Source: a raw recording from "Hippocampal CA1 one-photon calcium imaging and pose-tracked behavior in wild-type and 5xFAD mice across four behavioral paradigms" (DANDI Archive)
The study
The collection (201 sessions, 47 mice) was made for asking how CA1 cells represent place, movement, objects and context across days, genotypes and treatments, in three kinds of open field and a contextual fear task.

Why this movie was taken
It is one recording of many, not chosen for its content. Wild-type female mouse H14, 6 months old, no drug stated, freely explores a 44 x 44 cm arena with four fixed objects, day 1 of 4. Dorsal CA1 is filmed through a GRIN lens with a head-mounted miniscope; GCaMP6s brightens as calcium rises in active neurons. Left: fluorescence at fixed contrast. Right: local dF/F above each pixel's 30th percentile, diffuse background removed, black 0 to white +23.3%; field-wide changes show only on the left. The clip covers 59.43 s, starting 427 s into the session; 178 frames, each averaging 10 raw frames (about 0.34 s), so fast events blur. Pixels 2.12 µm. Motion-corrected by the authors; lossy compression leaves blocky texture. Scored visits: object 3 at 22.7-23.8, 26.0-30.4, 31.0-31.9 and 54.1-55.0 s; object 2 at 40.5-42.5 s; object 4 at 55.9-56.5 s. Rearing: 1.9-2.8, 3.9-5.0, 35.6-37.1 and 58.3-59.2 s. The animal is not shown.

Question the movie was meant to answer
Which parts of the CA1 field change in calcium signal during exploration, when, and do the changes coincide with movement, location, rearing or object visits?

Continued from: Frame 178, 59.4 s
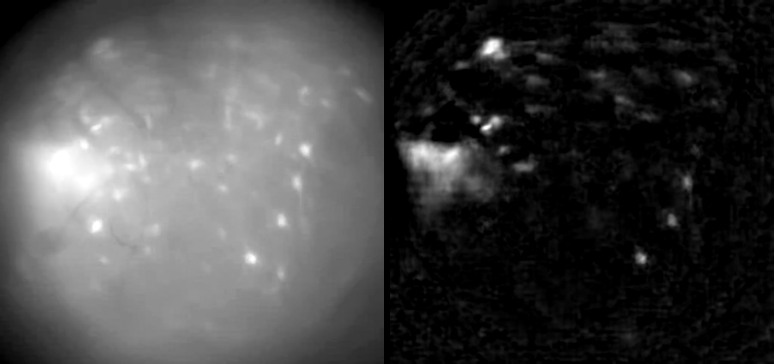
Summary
CA1 pyramidal cells integrate CA3 and entorhinal input, and GCaMP6s reports their firing as calcium signals that outlast the spikes. Here, activity stayed sparse and passed between neurons, mostly in one cluster near a field edge. One cluster neuron rose at about 3 s, was strongest until about 8.7 s and stayed raised to 14 s. Neurons at the outer edge then switched on in turn (13-19 s), and two of them fired again almost together in a surge (20.8-21.8 s) before separating by 25.5 s. Recruitment broadened step by step at 27.2-29.2 s during an object 3 visit and contracted by 33.9 s. Other edge and inward cells took over at 34.6-41 s, some of them already active earlier. An elongated neuron began firing at 41.3-41.6 s, peaked near 46 s and declined from about 51.5 s. A weaker set replaced it, and at 58.4-59.4 s a very large rise erupted at the edge. Most of the far side of the field stayed near baseline. Haze fluctuated, and stretched sources are probably somata distorted by the off-axis lens, so diffuse signals are less certain evidence of firing than compact ones. Steady cells shifted sideways by less than a micrometre and kept their widths to within about 4%, which argues against large motion or focus changes where they lie.

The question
The movie answers this partly. Where and when calcium changed is clear: mainly the edge cluster and its surroundings, with fewer opposite-side sources (0.0, 13.8, 26.2, 42.6 and 59.4 s). Coincidence with behaviour is weak. The 20.8 s surge preceded object 3 contact but followed the animal's move from wall to centre at 20.5 s. The 34.6 s rise preceded a rear and came as the animal reached a corner. The elongated neuron started within the object 2 visit, just after entry to the centre (40.9 s), but outlasted both by many seconds and did not fire on earlier entries. One small edge cell rose during two rears in corners (2.4 and 35.6 s) but not anew at the second rear, nor at the last, by the wall, so it is a candidate for corner rather than rearing. Wider recruitment at 27.2-29.2 s and the final eruption overlapped a visit and a rear, but did not recur at others. Total active area was similar in centre, wall and corner. In another clip the same mouse, sitting in a corner on day 3, shows at least as much activity on the same side of the field, so this level of activity does not require exploration. The zones are too coarse to test place fields, and the listed speeds (2 s means up to 123 cm/s in a 44 cm arena) are implausible, so movement cannot be tested. The few events cannot separate coincidence from tuning.

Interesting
1. The final eruption (58.4-59.4 s) far exceeds one in-focus soma. It could be synchronous firing, out-of-focus cells or the start of an abnormal calcium wave. Its width of about 200 µm resembles reported virus-related waves (200-300 µm), but those advance at 5-25 µm/s (PMC11265795) and this one brightened far faster than such an advance would explain. The resting clip of the same mouse shows nothing as large. I am confident it is large, but unsure of its cause. Later raw frames would show whether it propagates; simultaneous field recordings would test for hypersynchrony.

2. Several sites fire again after long gaps: an outer-edge neuron at about 15, 22 and 36 s, a cell across the field at 19 and 39 s, the larger newcomer at 18, 24 and 51 s, and an edge source at 10.7, 26 and 59 s. The repeats often fall in different zones (wall, then centre or corner), so no simple zone explains them, though smaller place fields or shared states could. Identity is fairly sure for the compact sites, which coincide within a few micrometres, and less so for the stretched edge source. Cell extraction and position-aligned maps across the session would test this.

3. Several of the brightest steady cells show little dF/F, and two opposite-side ones brighten slowly over the second half of the clip, with a third rising at about 57-58 s. They may express much indicator, have high resting calcium or be unhealthy, and the slow rise may be firing or a slow focus or background drift. Their steadiness is fairly sure, the cause is not. Whole-session traces and histology for nuclear GCaMP filling and interneuron markers would help.

